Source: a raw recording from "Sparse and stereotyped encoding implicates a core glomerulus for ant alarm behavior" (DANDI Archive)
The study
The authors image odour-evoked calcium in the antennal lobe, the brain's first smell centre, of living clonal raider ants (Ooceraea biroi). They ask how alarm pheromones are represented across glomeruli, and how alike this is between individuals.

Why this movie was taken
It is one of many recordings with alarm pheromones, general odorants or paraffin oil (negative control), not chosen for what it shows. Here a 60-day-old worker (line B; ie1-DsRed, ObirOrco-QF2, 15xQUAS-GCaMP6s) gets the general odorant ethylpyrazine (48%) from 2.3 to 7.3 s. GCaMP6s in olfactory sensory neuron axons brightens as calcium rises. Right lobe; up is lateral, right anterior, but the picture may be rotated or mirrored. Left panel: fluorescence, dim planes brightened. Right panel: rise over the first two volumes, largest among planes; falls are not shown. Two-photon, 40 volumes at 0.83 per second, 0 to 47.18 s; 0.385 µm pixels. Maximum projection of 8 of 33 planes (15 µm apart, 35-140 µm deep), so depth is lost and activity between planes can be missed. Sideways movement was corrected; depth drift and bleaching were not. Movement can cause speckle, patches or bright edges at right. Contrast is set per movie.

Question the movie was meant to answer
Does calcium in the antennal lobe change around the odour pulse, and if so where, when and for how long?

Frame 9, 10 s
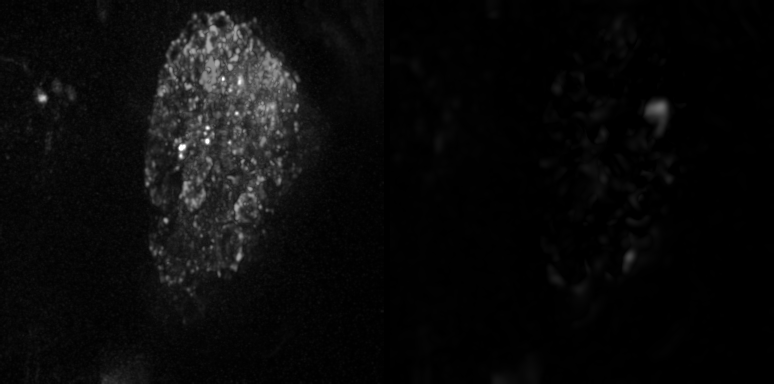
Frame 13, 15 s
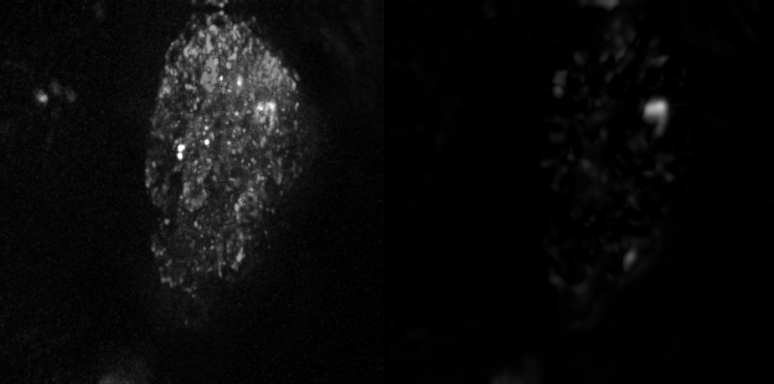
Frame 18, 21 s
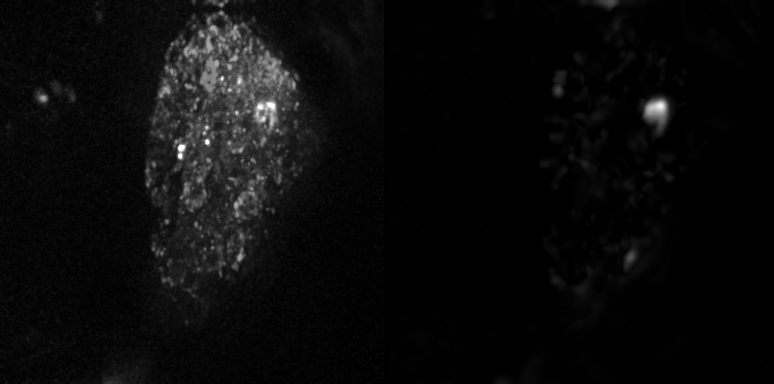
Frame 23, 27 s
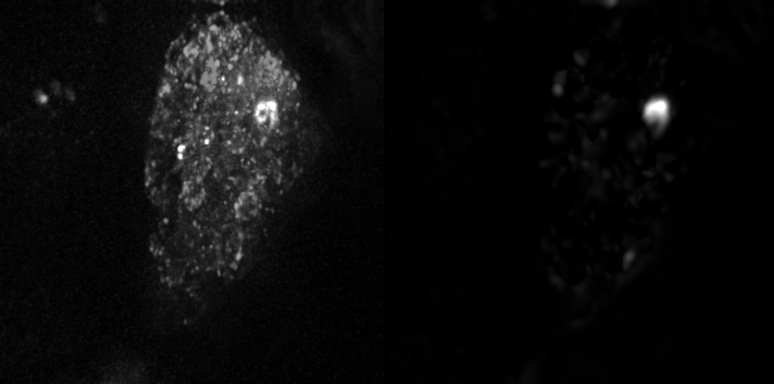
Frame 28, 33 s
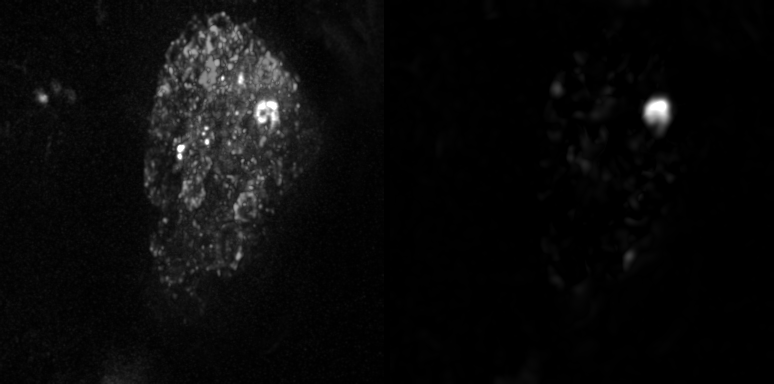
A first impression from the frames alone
Sensory axon calcium keeps climbing about 25 s after a 5 s odour pulse and stays high to the end. Frames: the patch is faint at 6 to 7 s, clear at 8 s, keeps growing to about 33 s, and is still about five sixths of peak at 47 s, almost 40 s after odour off. Knowledge: GCaMP6s decays within seconds once calcium falls, so the indicator alone cannot explain a continued climb. Inference: the axons may be driven by odorant retained at 48%, receptors slow to close, self-sustained firing, facilitated axonal calcium entry, or slow clearance. Input that ramps without adapting would give downstream neurons a signal lasting far longer than the stimulus, unlike a simple on-response. The notes report a similar long course at the matching site in a second ethylpyrazine recording from this ant, so it is probably not a chance depth shift.

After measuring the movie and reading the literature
Smell-neuron calcium long outlasts a five-second odour pulse
In three of four recordings from ants given five seconds of ethylpyrazine, one small spot of sensory nerve endings in the brain's smell centre went on brightening after the odour was switched off and was still bright when recording ended 40 seconds later.

Tests that would settle the cause cannot be run here: odorant at the antenna, antennal spikes, a paraffin-oil trial, dilutions, and the full 33-plane stack. What follows concerns what is seen.

One hook-shaped glomerulus near the anterior edge is at baseline until about 6 s, at 7% of its peak when the valve closes (7.3 s), half-way at 13.8 s, 80% at 21.7 s, maximal at 32.7 s and still 82-87% at the end. The left panel triples in place while its surround stays flat; never-clipped pixels agree; the lobe as a whole dims.

Depth is the main worry. The tissue jumps between frames 4 and 5 and drifts afterwards. Drift components correlate with the patch (0.65, 0.44, -0.49), one moves during onset, and one peaks at 30-31 s, with the patch. Between 10.9 and 25.4 s the two largest show no trend while the patch doubles, so a rise lasting at least 15 s after offset is well supported; the final 10-20% and the peak time are not. A maximum over 8 sparse planes could shape this curve, but is unlikely to create the same ring in two trials.

Persistence appears in 3 of 4 ethylpyrazine recordings and 2 of 3 ants; the fourth cannot be scored because of motion, which itself produces lasting one-frame steps. All three rise after offset, by about 25, 17 and 6 s, and end at 0.87, 0.79 and 0.53 of peak. The 25 s climb is therefore 1 of 4, and it varies within one ant. Whether the other ant's patch is the same glomerulus is not established. Ethanol gave no sustained signal at this site (1 of 1), yet a small spot elsewhere did climb after ethanol to 59% and then decay, so a slow climb may not be unique to ethylpyrazine.

The mechanism is untested. Odorant was 48% v/v, so odorant lingering in the apparatus, on the antenna or on receptors is the simplest main cause (about 0.55). A weaker patch fading first in the repeat fits this, but is depth-contaminated. Residual odorant alone does not readily give continued climbing; presynaptic calcium release or slow clearance may add or dominate (about 0.3). GCaMP6s decay alone cannot explain it, as the first reader said; non-adapting input is not shown, because calcium is not spikes.

The kind of effect is known: fly sensory terminals answer a 5 s odour with calcium for about 40-90 s, partly from stores (PMC3226658). What is left as new is a single-glomerulus case in an ant. The source paper could not be opened; its sister paper reports no duration for ethylpyrazine in the text read.

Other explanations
1. Intrinsic slow axonal calcium (store release, feedback, slow clearance), about 0.3. For: fly ORN terminals after a 5 s odour respond for about 40-90 s with a delayed store-dependent component (PMC3226658). Not tested here.
2. Depth drift as main cause, about 0.05; likely contributor to the late timing. For: jump at frame 5, PCs correlate with the patch, PC1 peaks with it; rec_15994575 also drifts while rising (frame-1 correlation 0.90 at frame 5, 0.67 at frame 9; patch against PC1/PC2 -0.66/-0.58); rec_15991077 shows motion giving lasting rises. Against: two trials with different drift courses light the same ring, in place, with a flat surround.
3. GCaMP6s decay or saturation alone, about 0.05. It decays in seconds (established knowledge), so cannot climb 25 s; saturation could lengthen a plateau.
4. Light damage or calcium overload, about 0.05. Against: begins with odour in 3 recordings and declines in rec_15991605.

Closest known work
Nearest: PMC3226658 (opened). Same: ORN axon terminals, 5 s odour, odour-dependent calcium lasting about 67, 40 and 90 s, with a delayed store-dependent component. Different: Drosophila, aequorin, region-wide signal. Left as new: one ant glomerulus, ethylpyrazine, and a brightness climb after offset lasting up to 25 s in one trial.
PMC4994068 (opened): fly OSNs fire on after intense pulses; presynaptic calcium kinetics substantially prolonged; seconds.
PMC6581506 (opened): fly ORN axon calcium stays sustained where firing adapts; mainly during odour.
PMC5960692 (opened): on, off and prolonged classes in fly ORN axons after 10 s odour.
PMC2841603 (opened): Camponotus projection neurons; some maxima after offset, several-second return, some prolonged tonic responses.
PMC11265976 (opened): same ant line, 48% ethylpyrazine, no duration reported for it in the text read.

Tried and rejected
Clipping (never-clipped pixels agree); bleaching (wrong sign); repeated frames (none). Depth drift as whole explanation: rejected on repeat and stable position, but not fully removable; my earlier statement that drift was nearly flat from 7 s was too strong, since PC0 moves until about 10 s and PC2 throughout. Projection: the movie is a maximum over 8 of 33 planes, 15 um apart, and dF/F is the largest among planes against two volumes; this can turn depth shifts into rises, distort amplitude, and hide falls. It could shape the curve but is unlikely to produce the same ring twice. Main y,x 260,240 is not a second response: it steps to 81% in one frame at the jump. In rec_15991605 the left-panel pattern check failed (correlation at most 0.25), although left brightness at the patch does rise, 114 to 142.

